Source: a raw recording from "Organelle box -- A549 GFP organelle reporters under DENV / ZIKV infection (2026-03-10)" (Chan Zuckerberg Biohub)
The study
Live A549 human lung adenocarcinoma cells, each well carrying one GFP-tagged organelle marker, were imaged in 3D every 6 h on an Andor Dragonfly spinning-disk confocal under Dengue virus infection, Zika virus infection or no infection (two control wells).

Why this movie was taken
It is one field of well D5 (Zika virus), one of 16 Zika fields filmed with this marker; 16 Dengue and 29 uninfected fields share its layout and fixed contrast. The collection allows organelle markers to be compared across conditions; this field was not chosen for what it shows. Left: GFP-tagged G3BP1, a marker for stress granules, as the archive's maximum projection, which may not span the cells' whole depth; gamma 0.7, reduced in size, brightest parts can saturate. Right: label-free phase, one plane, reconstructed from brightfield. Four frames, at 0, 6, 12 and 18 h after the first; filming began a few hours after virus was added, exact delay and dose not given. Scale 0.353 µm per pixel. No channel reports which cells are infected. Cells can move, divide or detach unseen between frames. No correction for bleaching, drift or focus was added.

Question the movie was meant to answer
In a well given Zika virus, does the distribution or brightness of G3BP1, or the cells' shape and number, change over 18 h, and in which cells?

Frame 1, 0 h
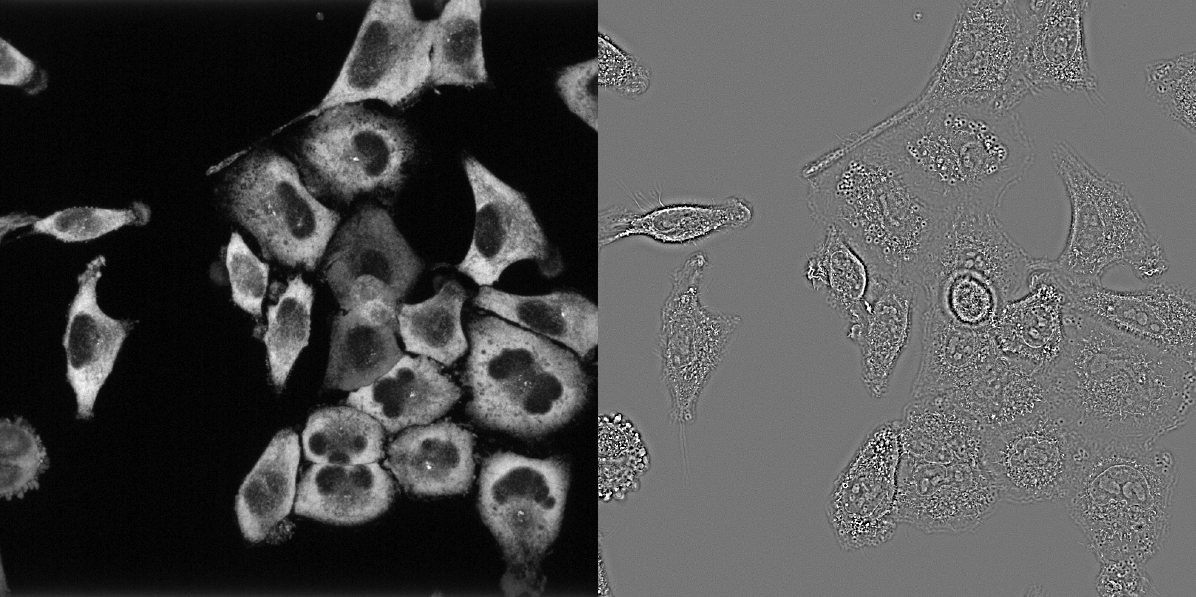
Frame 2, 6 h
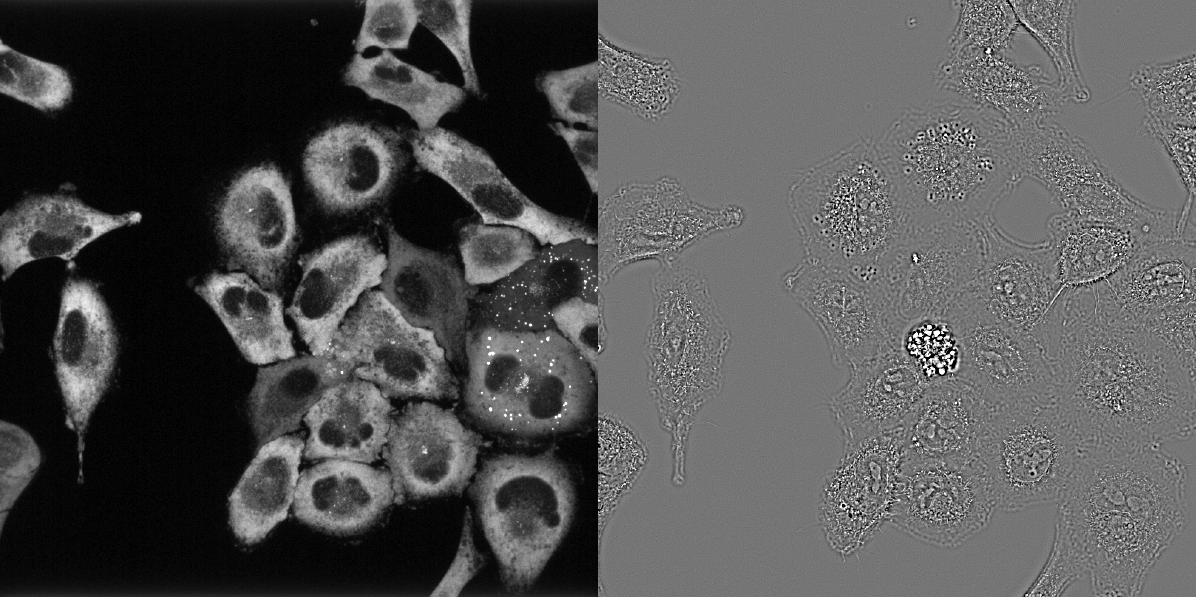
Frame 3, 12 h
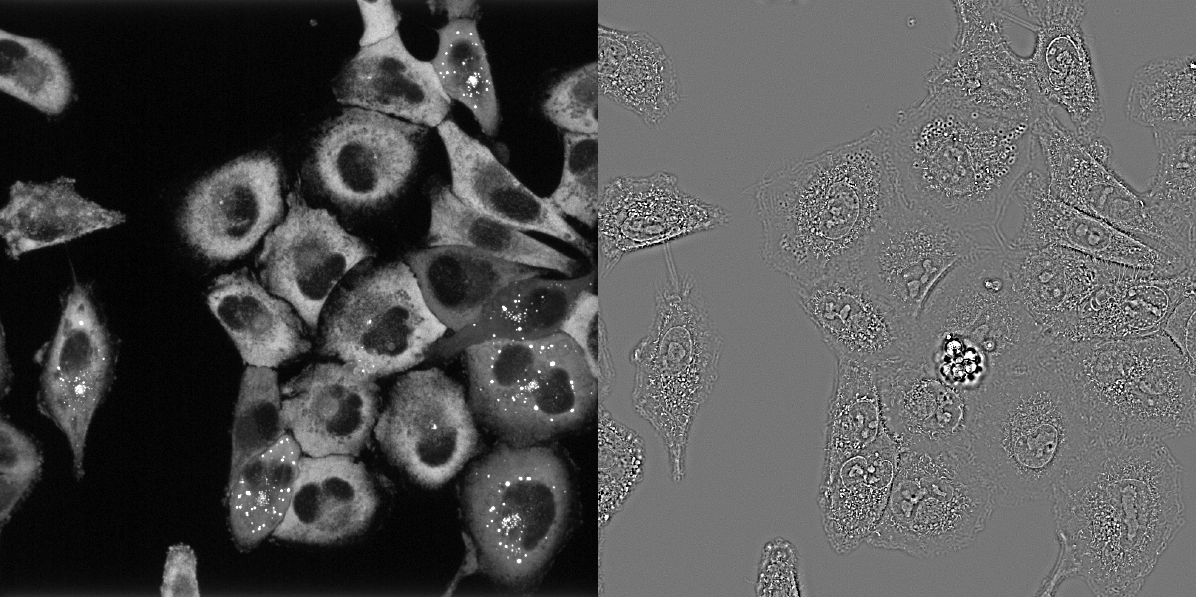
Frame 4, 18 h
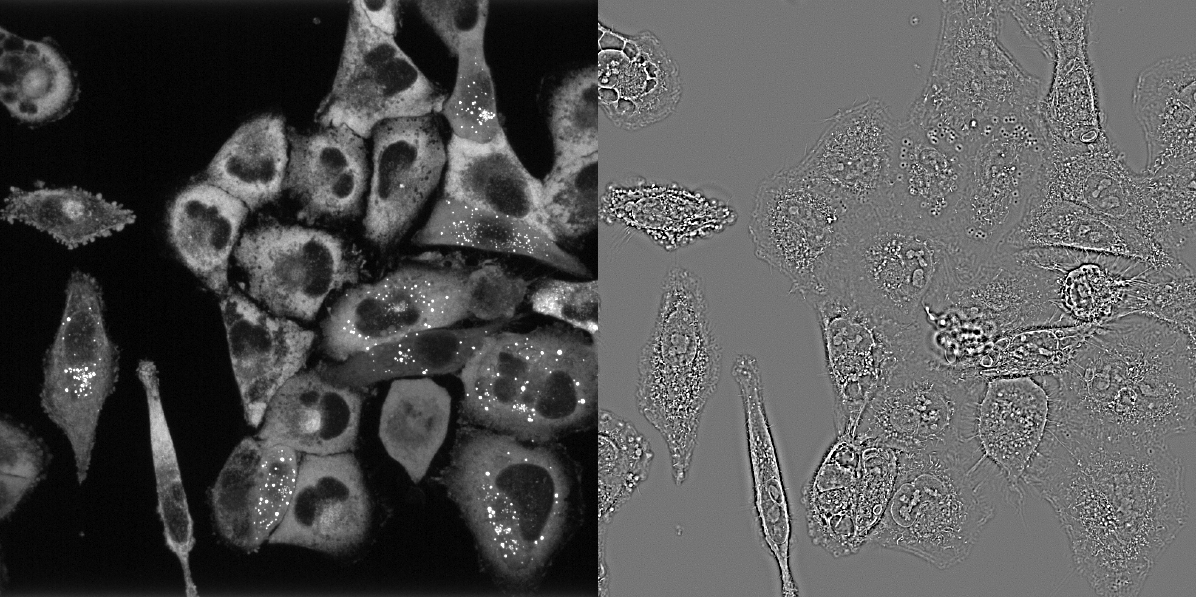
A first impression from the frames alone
Foci and visible damage mostly fall in different cells. Seen: by 18 h at least eight cells hold foci and most stay spread. The large-vacuole edge cell, the blebbed left-edge cell, the triangular cell with gaps and the rounded vesiculated body show no comparable granule response. No tracked granule cell clearly collapses, including those positive for 12 h. Inference: this may be two outcomes of infection, with condensation marking an RNA-sensing state that delays damage, and damage arising where virus suppresses granules. Alternatively, foci mark an earlier stage and those cells die after filming ends, or foci dissolve before damage between frames. The numbers are small and infection is unmarked.

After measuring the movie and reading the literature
Some Zika-exposed granule cells also become damaged
In one well given Zika virus, most cells with G3BP1 granules stayed spread, but 3 to 6 of 27 became damaged within 6 hours, a rate that these few cells cannot tell apart from cells without granules.

The tests this claim most needs cannot be run here: no channel shows infection or death, and 6 h intervals can hide brief granules. Damage was scored by one unblinded eye in fields of one Zika well.

When cells sense viral RNA, G3BP1 can gather into granules. The first reader saw granules in spread cells and damage in others, and suggested two fates, one protected. The picture is largely there. Compact foci rise from 10 to 93 in the main field, and likewise in three other Zika fields and one Dengue field, but not in one uninfected field. The vacuolated edge cell and the blebbed cell show none in four frames. Across four Zika fields at 18 h, strict counting finds foci in 2 of 28 damaged and 24 of 93 undamaged cells (p=0.04), though five of nine settings show no difference.

The rule has exceptions. Of 27 cells with granules at 12 h, 6 were read as newly damaged at 18 h, against 19 of about 98 without (p=0.79). Three are clear: ZIKV_5 (115,150), ZIKV_11 (440,310) and ZIKV_11 (130,480). Three are uncertain: the rounding cell in the main field and two neighbours in ZIKV_14, where debris may lie over the site. Dropping these gives 3 of 24, still no detectable difference. The interval for granule cells, 9-42%, cannot exclude moderate protection, and uninfected cells dilute the other group.

Do granules fade as damage begins? Three of 6 damaged granule cells lost nearly all compact foci against 1 of 21 undamaged (p=0.025), but without the ZIKV_14 site it is 1 of 4 (p=0.30), and two damaged cells kept theirs. This remains a lead. Counting against a shared path, all 19 damaged negatives looked focus-free at 12 h, and about 11 formed large clear vacuoles, against 1 or 2 granule cells (p>0.4).

My reading, about 60%: granules and damage overlap; granules neither exclude damage nor clearly precede it. The protective idea is untested rather than disproved. The projection may miss foci in rounded cells or overlay debris, so it could produce part of the snapshot separation, but not the rise in foci.

No paper accompanies the record. The nearest opened paper, PMC10830107, reports granules in 10% of Zika-infected cells in fixed A549 experiments. PMC6613768 reports about 10% in Huh7, PMC7008361 dynamic G3BP1 bodies, PMC9555206 Zika vacuoles. What is left as new is the same-cell order of events, in few cells.

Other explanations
1) Two outcomes, granules delaying damage (first reader's inference): about 20%. For: 21/27 granule cells not newly damaged; strict snapshot separation; vacuoles mainly in negatives. Against: no lower forward rate found (22% vs 19%). Not excluded: the interval is wide (9-42%), and uninfected negatives dilute their rate; if half the undamaged negatives were uninfected it would be 6/27 vs 19/58, still p=0.44. Needs an infection reporter; cannot be run here.
2) Foci mark an early stage that all damaged cells pass through: about 10%. For: a few foci-to-damage sequences. Against: 19 of 25 damaged cells focus-free at 12 h; main edge and blebbed cells focus-free in 4 of 4 frames. Pulses under 6 h would be missed.
3) Projection, focus or display: about 10%. The projection may miss part of a rounded cell's depth and so hide its foci; it also overlays neighbours' or debris foci, and gamma and saturation affect counts. This could produce part of the snapshot separation, and could explain the ZIKV_14 top site. It does not produce the rise itself, absent in the uninfected field, and foci are resolved in rounded ZIKV_5 cells.

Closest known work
Nearest: PMC10830107 (opened, passages read): 24 h after infection 10% of ZIKV-infected and 40% of WNV-infected cells had stress granules in its A549 experiments, nearly all p-eIF2alpha positive. Same: granules in a minority. Differs: fixed cells; passages read do not follow granule cells to damage.
PMC6613768 (opened, passages): about 10% of ZIKV-infected Huh7 cells with TIA-1 granules; ZIKV restricts arsenite granules. Differs: fixed, other line and marker.
PMC7008361 (opened, passages): small G3BP1 bodies made through RNase L; live granule assembly and disassembly. Differs: poly(I:C) in the live passages read, no damage follow-up there.
PMC9555206 (opened, passages): Zika vacuolization in neural progenitors; cites Monel 2017 (not opened) on vacuolization and paraptosis-like death in HeLa, fibroblasts, astrocytes. Differs: no G3BP1.
PMC9562925 (not opened, abstract start): persistence or clearance of granules linked to death or survival under non-viral stress.
Left as new: only the live, same-cell order of granules and damage, in few cells.

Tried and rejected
Low-threshold foci counts (>50: 76-158 per uninfected frame) count texture; >110 keeps that field near 4 but misses one dim cluster seen by eye. Phase SD (48 damaged, 37 undamaged; 42 focus-positive, 37 negative) depends on thickness and did not replace the eye. A check crashed on an empty label; its table was redone in a check. Earlier wording that granules 'often' fade with damage was narrowed after checks. Not run: blinded scoring, full tracking of all negatives, infection or death marker, shorter intervals, well A5, second Dengue field.

